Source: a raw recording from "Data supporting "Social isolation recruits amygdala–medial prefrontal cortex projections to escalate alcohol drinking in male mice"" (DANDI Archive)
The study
The authors ask how social isolation and the pathway from the basolateral amygdala to the medial prefrontal cortex affect alcohol drinking and neural responses to alcohol and social contact in male mice.

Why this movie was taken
It is one of many miniscope recordings made before or during isolation in a cued two-bottle task. Freely moving mouse Cohort13b-M1-2 was filmed during isolation, through a GRIN lens in prelimbic (medial prefrontal) cortex. GCaMP7f brightens when a neuron is active. Left: background-filtered fluorescence. Right: rise above each pixel's baseline (its 25th percentile in this clip), a difference and not dF/F. The cue light at 9.8 s (trial 1 of 30) signals about a minute of access to alcohol (15%) and water, without optogenetic stimulation. Recorded licks: water, 4 from 26.3 to 26.6 s; alcohol, none. The clip runs 0 to 59.7 s (200 frames, about 0.3 s apart, each averaging 3 raw frames), so it stops before the access minute ends. Contrast is fixed; no motion or bleaching correction was added, so shifts can mimic signal changes. One-photon images mix depths. Spatial scale is not recorded; the picture may be rotated or mirrored. The excerpt was not chosen for its content and may be uneventful.

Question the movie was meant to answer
Does activity of prelimbic neurons change around the cue and licking, and if so, in which cells and when?

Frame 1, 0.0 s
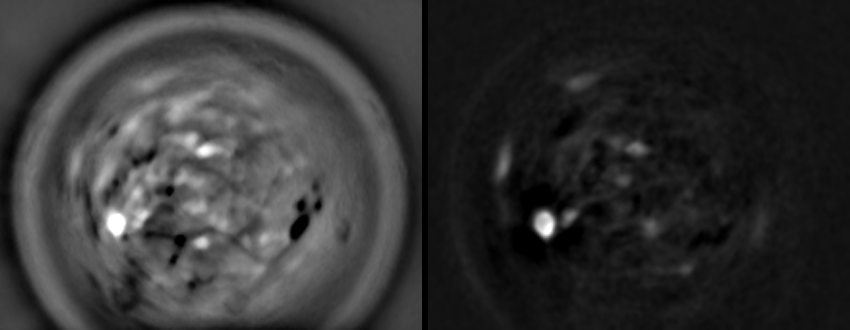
This is a patch of prelimbic cortex in an awake, socially isolated mouse, where neurons carry GCaMP7f. When a neuron fires, calcium enters through voltage-gated channels, binds the sensor and brightens the soma; pumps and buffers then clear it, so the glow outlasts the spikes. In other work, prelimbic cells integrate input from the basolateral amygdala, thalamus and other cortex, and help link cues to actions. The recording asks whether any of these cells change their activity around the cue at 9.8 s, which opens access to alcohol and water, and around the brief bout of water licking at 26.3 s.

Before the cue, the network is already active but sparsely so. One neuron near the edge of the lens field stands far above its own baseline, probably from a recent burst of spikes whose calcium has not yet cleared. The dark surround is probably produced by background filtering, so it is not evidence of inhibited neighbours. A smaller source beside it and several scattered cells are modestly raised, while most of the field sits near baseline. Many more patches are visible in the filtered image than in the rise map, so resting sensor fluorescence alone does not mean firing. The dark, partly branching gaps are probably blood vessels. This ongoing activity cannot be a response to the cue.

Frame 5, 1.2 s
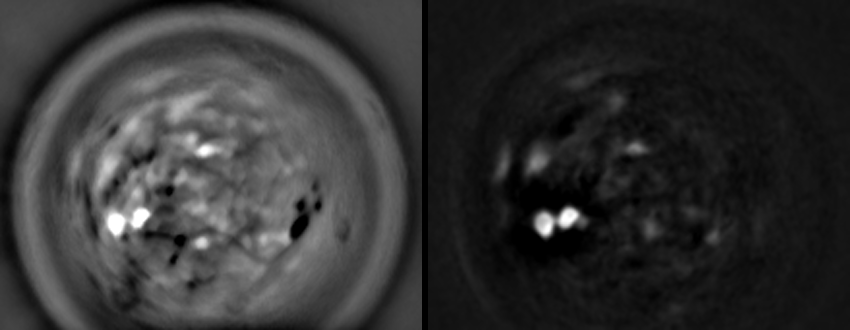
A second neuron beside the bright one has begun firing strongly, so active cells are being recruited well before the cue. Its signal is unchanged at 0.3 s, nearly doubles by 0.6 s and reaches the display's ceiling by about 1 s. That is the fast rise expected when a train of spikes admits calcium faster than the cell can clear it. Light spilling from its neighbour is an unlikely cause, because that neuron does not brighten, and movement is unlikely because surrounding cells and vessels stay in place.

The first neuron stays bright for over a second, so it is probably still spiking rather than only clearing calcium from an earlier burst, although clipping at its core could hide a slow decline. A third, dimmer and more diffuse source near the same lens edge rises from 0.3 s to a peak at 1.2 s, perhaps a deeper cell. Across the field, a cell beside the large dark gap starts to brighten from 0.9 s. Meanwhile, a faint central source fades. These staggered changes could reflect shared input or coincidence; they do not show that the cells are connected.

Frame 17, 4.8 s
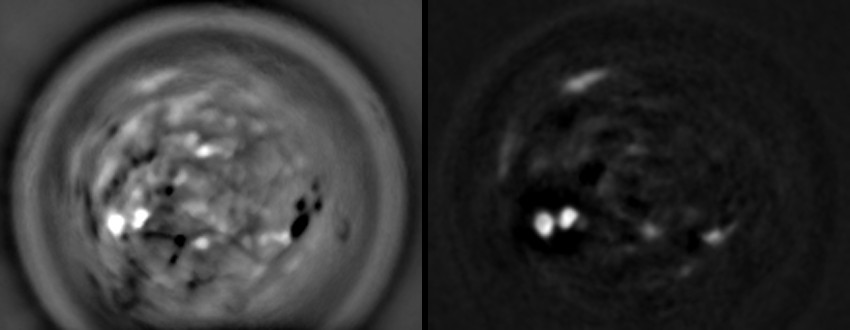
The active set of neurons is turning over while the animal is still waiting, about five seconds before the cue. Near one lens edge, a source starts to brighten at about 1.5 s, peaks near 3.0 s and then eases in small steps. That uneven course suggests a few bursts of spikes over a couple of seconds, with calcium clearing between them; its stretched shape probably comes from lens aberration. Across the field, the cell beside the large dark gap rises in two steps, near 1.5 and 3.3 s, and then partly declines. A second burst added before the first had cleared would do this. Slight movement of that gap's edge may contribute, since a thin streak comes and goes there.

Meanwhile, the diffuse third source and the central source fade over seconds, as expected when firing slows and pumps clear calcium. The second neuron of the bright pair dims slightly after its early peak, so its strongest firing has probably passed, yet both stay far above baseline. These staggered rises and falls set the background against which any cue response must be judged.

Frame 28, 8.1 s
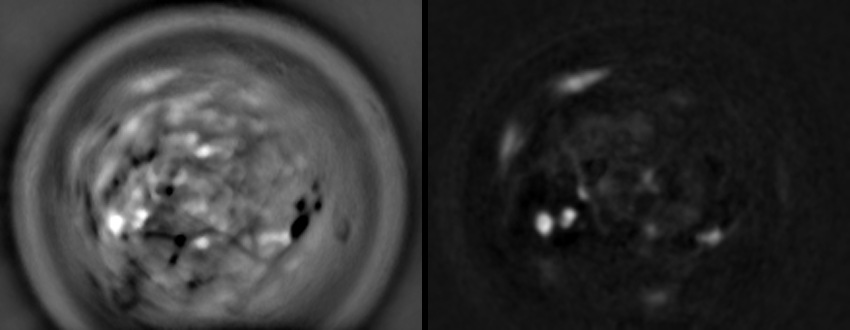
The prelimbic network recruits a new set of cells about two seconds before the cue, while its earlier participants quieten. By 8.1 s, a small source and a faint thin process running from it stand out beside a dark gap, having been indistinct at 7.5 s. This is probably a neuron whose spikes have let calcium into its soma and a dendrite, although a slight shift of the gap's edge could contribute. A central source with short radiating extensions emerges from about 7.2 s and persists, and another appears near the opposite margin by 8.1 s. A diffuse source at the lens edge, farther out than the third source of 1.2 s, has been strengthening since about 4 s and reaches its highest level so far.

Meanwhile, the second neuron of the bright pair dims gradually, consistent with calcium clearance outpacing weaker firing; its partner falls only slowly. The cell beside the large gap brightens again until about 6.6 s and then fades. Because the cue has not come on, these near-coincident rises reflect ongoing activity, perhaps linked to unrecorded movement or shared input, and not a response to its light.

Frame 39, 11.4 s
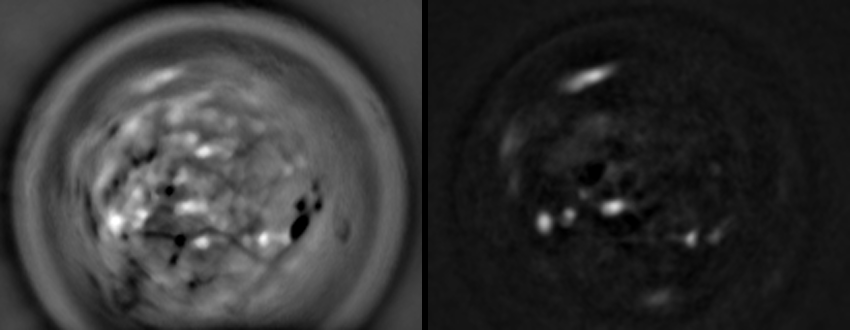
Two prelimbic neurons become strongly active shortly after the cue at 9.8 s. The farther of two cells beside the large dark gap starts to rise at 10.5 s and a central cell at 10.8 s; both peak near 11.1 to 11.4 s, consistent with spike trains bringing calcium in faster than it is cleared. Both also brighten in the filtered image, and their localized growth is hard to explain by tissue shift. GCaMP7f responds faster than this 0.7 to 1.0 s delay (half-rise about 0.13 s in mouse visual cortex, PMC10060165), so the firing probably follows orienting, movement or later processing rather than the first visual volley. Similar recruitment before the cue means that chance remains possible in this single trial.

The stretched source at the lens edge was already brightening from about 9 s and continues to do so, while the bright pair keeps dimming. The thin process noted at 8.1 s largely vanishes by 8.7 s although its adjoining source fades slowly over seconds. Faster calcium clearance in a dendrite or a slightly shifting gap edge could each explain that.

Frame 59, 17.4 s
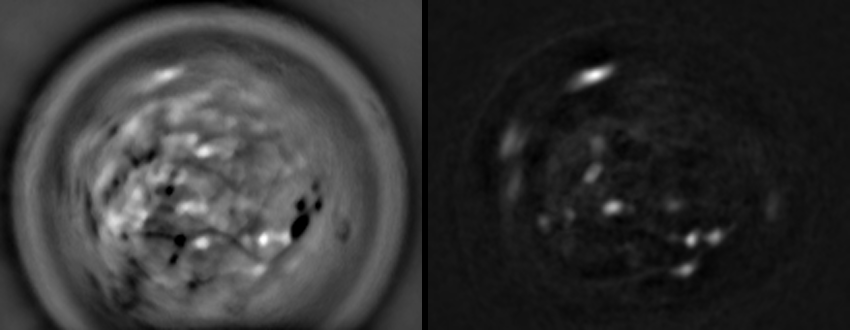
The cue-period neurons fire a second time during the access period, before any lick, and then wind down. The central neuron dims by 12.3 s, jumps at 12.9 s to its strongest level by 13.5 s and declines over about four seconds. The farther gap cell rises again from 13.2 s and the nearer one from 13.5 s; they peak near 14.1 to 14.4 s and dim slowly. Three onsets within about 0.6 s suggest shared input, though scattered light between the gap cells may add to their similarity and one sequence could be chance. Such slow declines suggest tapering firing, since GCaMP7f usually decays faster after brief activity.

The original bright pair sinks to a low level as calcium is cleared. A new source brightens below the gap cells from about 16.2 s. By 17.4 s an oval cell that had sat below its own baseline since at least 11.4 s rises above it, probably a quiet neuron resuming firing rather than inhibition being released. Diffuse sources at opposite lens edges brighten then too, so slight movement could contribute. With licking still nine seconds away, drinking itself cannot explain this turnover.

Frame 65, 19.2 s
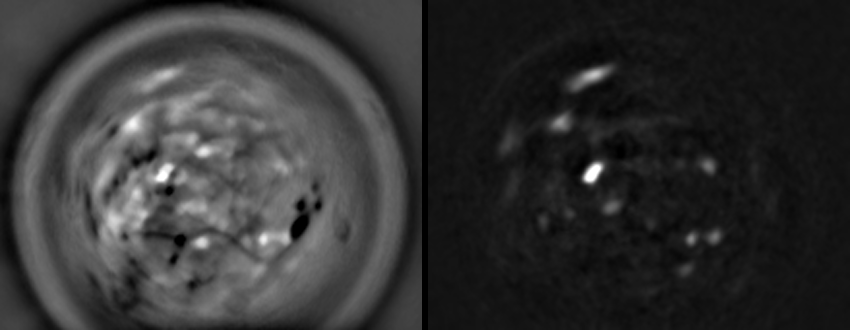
The oval neuron that had just risen above its baseline now fires strongly and becomes the brightest cell in the rise map. Its signal climbs steeply from 17.4 s; its core saturates from 18.3 s, but its unsaturated margin peaks near 18.9 s and has only begun to slip by 19.2 s. That suggests a spike train lasting more than a second. The filtered image brightens at the same cell while the diffuse lens-edge sources fade, so tissue movement now seems a poor explanation for its rise. Its darkened flanks are probably a filtering effect, not silenced neighbours.

Two other cells join at different times: one across the field appears by 18.0 s, and another near the stretched source emerges by 18.6 s and keeps brightening. A faint neighbour of the oval cell peaks near 17.7 s and fades. The central neuron, the gap pair and the cell below them continue to dim as calcium clearance outpaces entry. Activity is thus passing to different cells about seven seconds before licking; approach or other movement might drive this, but behaviour is not shown.

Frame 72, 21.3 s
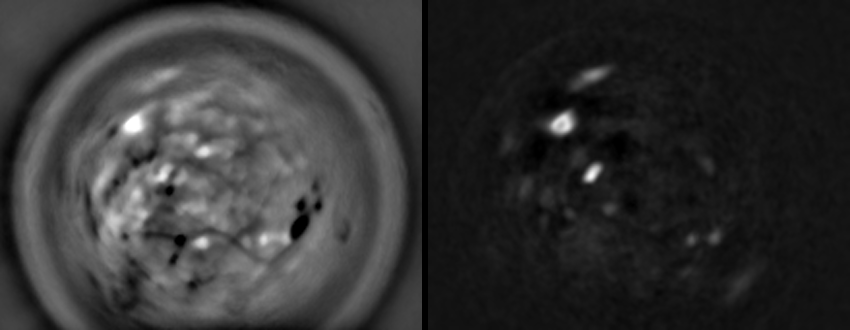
The neuron near the stretched source takes over as the field's dominant active cell, while the oval neuron quietens. Its signal climbs gradually over two to three seconds, suggesting repeated spiking that admits calcium faster than it is cleared. The same soma brightens in place in the filtered image, so tissue shift is an unlikely cause. By 21.3 s its rise forms a ring around a dimmer centre. The centre has been at the image's ceiling since about 19.5 s while the margin kept rising, so clipping explains the ring and a sensor-poor nucleus is not needed.

The oval neuron's margin has been declining steadily since about 18.9 s, although its clipped core looks high until 20.4 s, consistent with its spike train tapering. The cell across the field peaks around 19.5 to 19.8 s and is low by 21.3 s, a briefer episode, and the stretched source and gap pair also fade. These cells thus follow separate time courses rather than one shared surge. Licking is still five seconds away, so this turnover could accompany approach or simply continue the ongoing activity.

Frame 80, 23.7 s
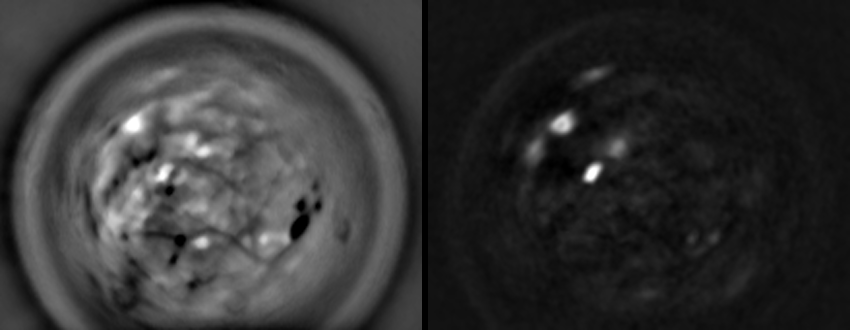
The oval neuron, which had been quieting, fires again and is once more among the brightest cells in the field about 2.6 s before the first lick. Its signal sinks until about 22.8 s, then climbs steeply to bright levels by 23.4 s without ever returning to its resting level; its margin reaches a lower peak than in the first episode. This looks like a second, smaller spike train adding calcium before the first load had cleared, and the cell keeps its place and shape, so tissue shift is unlikely.

Two neighbours join it. A source beside the ring-shaped cell brightens gradually from about 21.9 s, and a diffuse one next to the oval neuron rises from 22.8 s and is well above its baseline by 23.4 s, perhaps a deeper cell or mixed signals. The second of these rises almost with the oval neuron, which may reflect shared input, though scattered light could add to it.

The ring-shaped cell's clipped centre stays high but its margin has dimmed since about 21.6 s, and the stretched source and gap pair continue to fade. This could accompany approach to the spout, but similar recruitment occurred before the cue.

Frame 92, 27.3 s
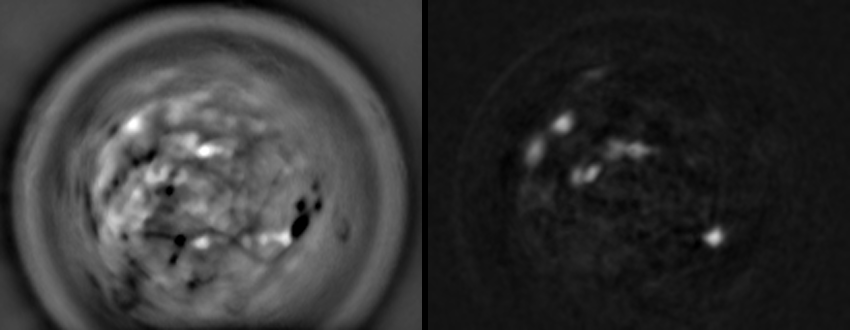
Three prelimbic sources become active around the water licks, the first recruitment timed near drinking. The nearer cell of the gap pair is still low at 26.1 s, starts to rise at 26.4 s and is bright by 27.3 s. A neighbour touching the oval neuron rises in the same frames, and another source emerges beside the diffuse one by 27.0 s, just after the last lick. That last source lies on a spot that was already raised in the first seconds of the clip, so it is not new to activity. The gap cell and this source brighten in the filtered image while the vessels keep their places. A faint streak along the gap's edge from 25.5 to 26.4 s hints at slight movement there, but cell-sized calcium signals are likelier than lick-related shift.

The cells active during the possible approach follow another course: the oval neuron tapers from about 24.3 s, well before the first lick, and the ring-shaped cell dims slowly as clearance outpaces entry. The source beside it brightens until about 25.5 s, then eases. The new firing could reflect mouth movement, taste or outcome, but three rises are no more than began in some earlier stretches without licks.

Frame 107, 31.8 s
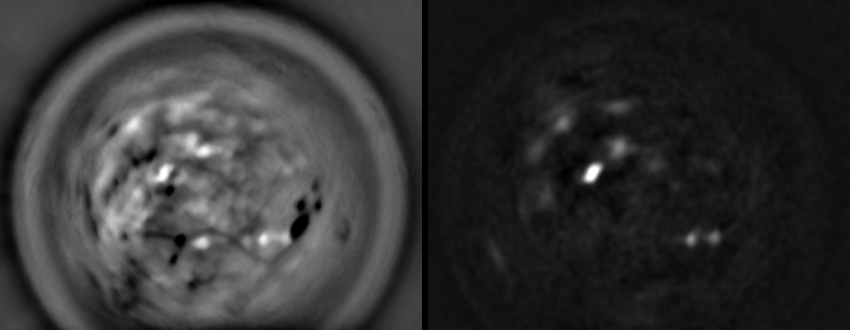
One member of the touching pair, by its place and shape the oval neuron itself, starts its third and longest strong episode just after drinking. It begins to climb at 27.6 s, 1.0 s after the last lick, and peaks near 28.5 to 28.8 s. Its margin then declines to a plateau by 30.6 s and edges up again by 31.8 s. One short burst would have decayed well before this, so renewed spiking probably keeps calcium entering. The diffuse source beside it fires again at 28.2 to 28.5 s, and an elongated source and the cell across the field flicker up with it, which may reflect shared input. The touching partner fades. Because the oval neuron fired similarly at 18 and 23 s, before any lick, it is not specific to drinking; recurring movement or internal state could drive it.

The gap cell recruited around licking dims as calcium clears, while its neighbour switches on at 29.7 s and is bright by 30.3 s. That lag of about three seconds argues against shared light making them one signal: they peaked together earlier but can fire separately. The ring-shaped cell and its neighbour keep fading.

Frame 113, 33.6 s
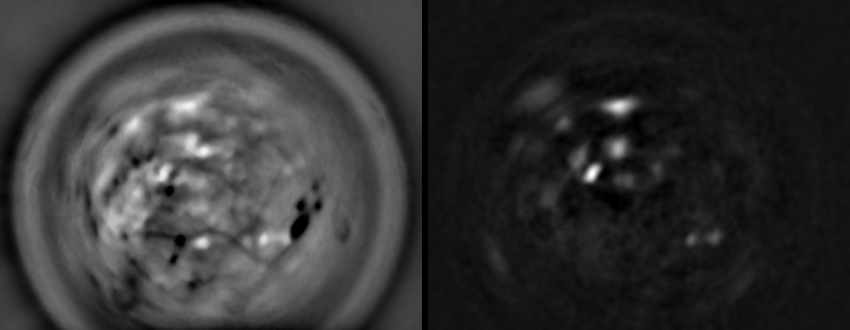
A cluster of prelimbic neurons around the oval cell becomes active one after another, five to seven seconds after the last lick, as the oval cell's long episode begins to wane. An elongated source and a rounder one between it and the oval neuron are already faintly raised at 31.8 s and climb together. The rounder one lies exactly where the diffuse source fired at 24 and 28.5 s, so it is probably the same cell firing again. It peaks near 32.7 s and eases, while the elongated source is still brightening at 33.6 s, so their spike trains probably overlap but end separately. Growth of the elongated source in the filtered image, with the vessels in place, favours calcium entry over tissue shift.

A dimmer source on one side of the oval neuron appears at 32.7 s and soon weakens; another on its opposite side emerges at 33.3 s, as a diffuse lens-edge signal strengthens. These fainter signals could include deeper cells, neuropil or slight movement. The oval neuron dims from about 32.4 s and the gap pair fades, consistent with clearance overtaking reduced firing. This delay makes a direct lick response unlikely, though later behaviour or ongoing activity could drive it.

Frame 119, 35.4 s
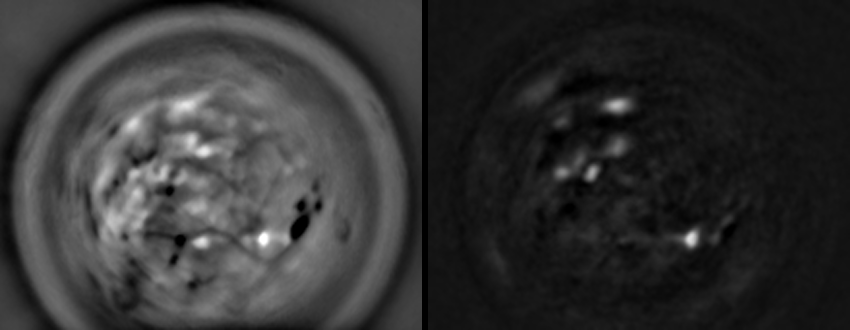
One neuron of the gap pair, the member farther from the large gap, fires strongly again about eight seconds after the last lick, while its partner keeps fading. Its signal is low through 34.5 s, then steps up at 34.8 s and climbs to 35.4 s, as expected when a spike train admits calcium faster than it is cleared. Its soma also brightens in the filtered image until the core saturates. The split again shows that the pair can fire separately. A faint thin line beside this cell brightens with it and tended to do so in its earlier episode at 11 to 15 s, so it may be one of its neurites; but it runs along a vessel-like line and streaks appear along the gap's edge by 35.4 s, so slight tissue shift cannot be excluded.

Beside the oval neuron, another source emerges from 33.6 to 33.9 s, peaks near 34.8 s and stays raised, probably through some continued firing. The elongated source crests at 34.2 s and then declines, as the oval and rounder ones already do, consistent with clearance outpacing reduced spiking. No lick accompanies this handover, so unrecorded movement or ongoing activity could drive it.

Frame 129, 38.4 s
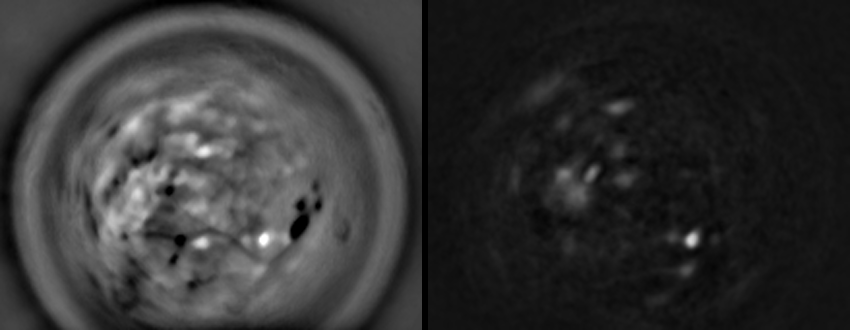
A broad, diffuse source next to the oval neuron becomes active about 10 s after the last lick, while the sharply defined cells around it keep quieting. It is barely raised at 36.3 s, grows through 37.8 s and then holds, brightening in the filtered image too. A slow, edgeless rise like this probably comes from an out-of-focus deeper cell or from neuropil, where calcium in many fine processes sums. A smaller source on the oval neuron's other side appears by 36.6 s, wavers and is clearer by 38.4 s, when a further source also emerges below the gap pair.

The gap cell's core stays saturated, but its margin peaks near 36.3 s and has lost about half its rise by 38.4 s. That is still much slower than GCaMP7f decays after brief responses (half-decay about 0.3 s in mouse visual cortex, PMC10060165), so dwindling spiking probably continues. The thin line beside it persists through 36.3 s and then fades while the soma stays bright, as a neurite clearing calcium faster than its soma would. The oval, rounder and elongated sources decline overall, as clearance outpaces reduced entry.

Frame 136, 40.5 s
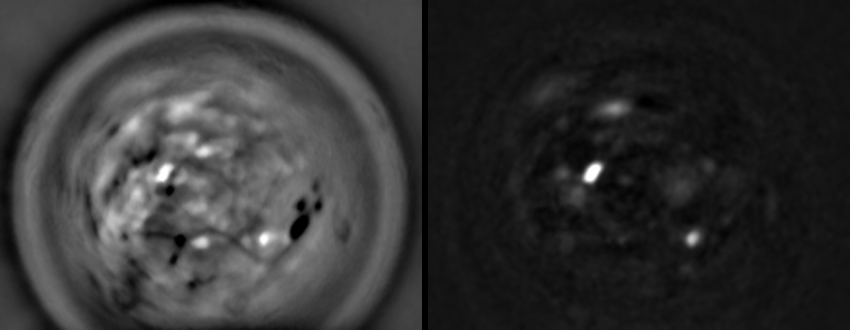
The oval neuron starts a fourth strong episode about 12 s after the last lick, with no cue or lick beside it. Its signal is low at 38.7 s, clearly raised at 39.0 s and clipped on the display from 39.6 s onward, as a dense spike train would produce when calcium enters faster than pumps clear it. The soma brightens sharply in place in the filtered image, so tissue shift is unlikely. Its steep rises near 18, 23, 28 and now 39 s, mostly away from licking, further weaken a drinking-specific role; recurring unrecorded behaviour or internal state remains possible.

Its neighbours do not join in: the broad diffuse source and the smaller one on the other side fade, and the gap cell dims slowly as clearance outpaces entry. A new, edgeless glow emerges across the field from 39.9 s, perhaps deeper cells or neuropil. The elongated source brightens again by 40.5 s, but a dark patch appearing beside it means slight movement may contribute.

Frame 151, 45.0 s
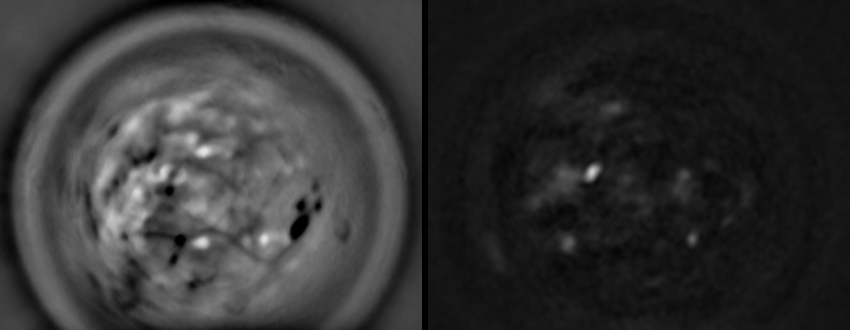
The prelimbic network mostly quietens, and the oval neuron's fourth strong episode tapers off. Its core looks saturated through about 42 s, but its margin has been falling since about 40 s, pauses from 42.0 to 43.2 s and then declines again; it is still raised at 45.0 s. The pause and the slow fall, compared with GCaMP7f's usual decay after a short burst, suggest that dwindling spiking keeps admitting some calcium. The gap cell also fades as clearance outpaces entry.

The broad diffuse source beside the oval neuron strengthens again from 41.4 s and lasts to about 44.4 s while the oval soma dims. These opposing courses make light spilling from that soma an unlikely explanation; deeper cells or neuropil remain plausible. A small source on the oval neuron's other side peaks near 42.3 s and fades. The dark patch beside the elongated source is gone by 41.4 s while the source stays bright, making calcium likelier there than shift alone.

A compact source near the branching vessel appears at 44.7 to 45.0 s, perhaps new firing, but a streak at the lens edge appears too, so movement may contribute. No lick accompanies these changes.

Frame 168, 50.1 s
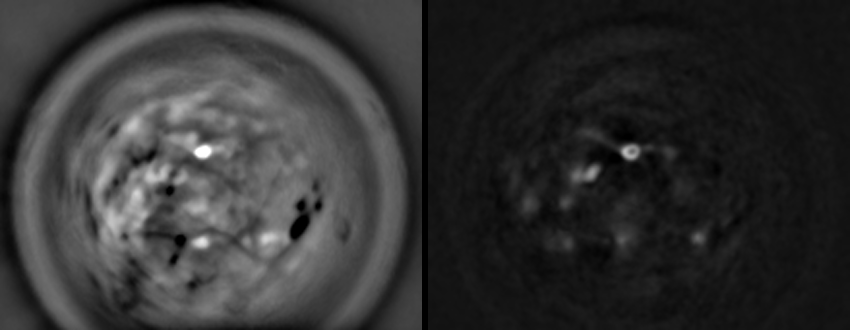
A neuron away from the large gap fires intensely about 23 s after the last lick, and calcium probably rises in its dendrites too. Its soma starts to rise at 49.2 s and dominates the field by 50.1 s, with thin processes on both sides. It occupies almost the same spot, slightly displaced, as the source that rose just after the water licks and was raised in the first seconds, and that source extended along the same process, so it is probably the same neuron firing again rather than a newcomer. Spikes spreading back into dendrites could open voltage-gated channels there. The processes appear with the brightening soma, away from the gap edge and while vessels stay in place, so this is better evidence for neurites than the earlier thin lines. Its dimmer centre is clipping, since the soma core is at the filtered image's ceiling.

The oval neuron fades until about 47.7 s and then edges up slightly, while the cell touching it brightens from 45.6 s to a peak near 47.1 s and eases. Dark arcs near the peak suggest slight movement, but the cell outlasts them. The compact source near the branching vessel peaks around 46 s and declines over seconds, now favouring a brief firing episode over shift. No lick accompanies these changes; unrecorded behaviour or ongoing activity could drive them.

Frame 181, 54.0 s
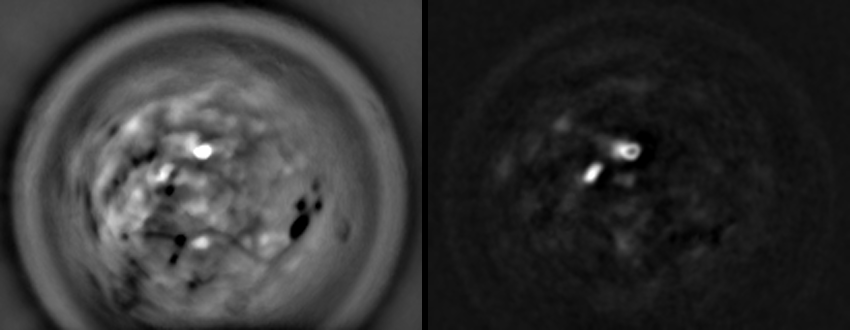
The oval neuron, the brighter member of the touching pair, starts a fifth strong episode about 27 s after the last lick. It fades until about 52.2 s, is still modest at 52.8 s, then is bright by 53.4 s and near saturation at 54.0 s. The same soma brightens in the filtered image, so a new spike train is likelier than movement and again needs no drinking. A small source on its other side rises with it at 53.4 to 53.7 s.

The neuron beyond it that fired at 50.1 s keeps a bright soma: its core is clipped, but its unsaturated margin rises until about 52 s and then holds through 54.0 s. One of its thin processes fades from 51.6 s and is gone by 53.4 s; the other weakens only partly. Thin dendrites, with more membrane per volume, usually clear calcium faster than the soma, which fits the first; the second may still receive spikes. The soma's steady margin suggests that firing continues.

A source touching that soma rises steeply from 53.1 to 54.0 s. It lies where the rounder cell fired at 33 s, so it is probably that neighbour rather than a proximal dendrite. Its near-coincidence with the oval neuron could reflect shared input or chance. The compact source near the vessel fades out.

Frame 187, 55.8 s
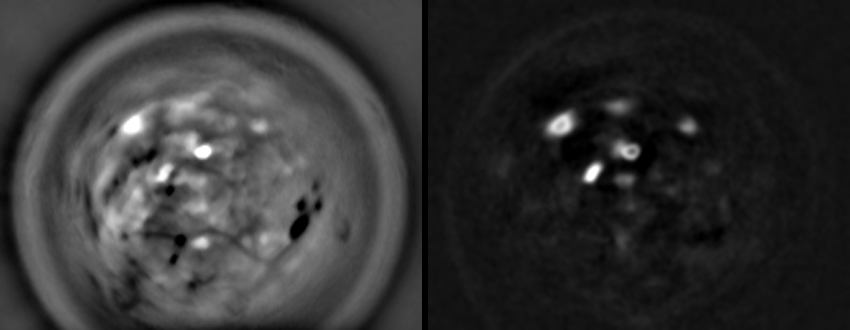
Several separate prelimbic cells become active within about two seconds, roughly 28 s after the last lick, while the oval neuron keeps firing. A large soma near the lens edge, in the place of the ring-shaped cell of 21.3 s, climbs steadily from a faint rise at 54.0 s, as repeated spiking would produce when calcium enters faster than it is cleared. A cell across the field appears at 54.3 s, peaks by 54.9 s and eases, suggesting a brief burst; a source beside the oval neuron follows a similar course. The elongated source that fired at 33 to 34 s rises again only from 55.2 s.

Shared input could explain these clustered onsets, but their different courses argue against one uniform surge. Both outer cells also brighten in the filtered image with vessels in place, so shift is unlikely. The large soma's dim centre appears once its core reaches the image's ceiling near 54.6 s, so it is clipping and not a sensor-poor nucleus. The oval neuron dips slightly at 54.3 to 54.9 s and recovers by 55.8 s, probably through renewed spiking, while the source touching the soma beyond it weakens. No lick accompanies this recruitment.

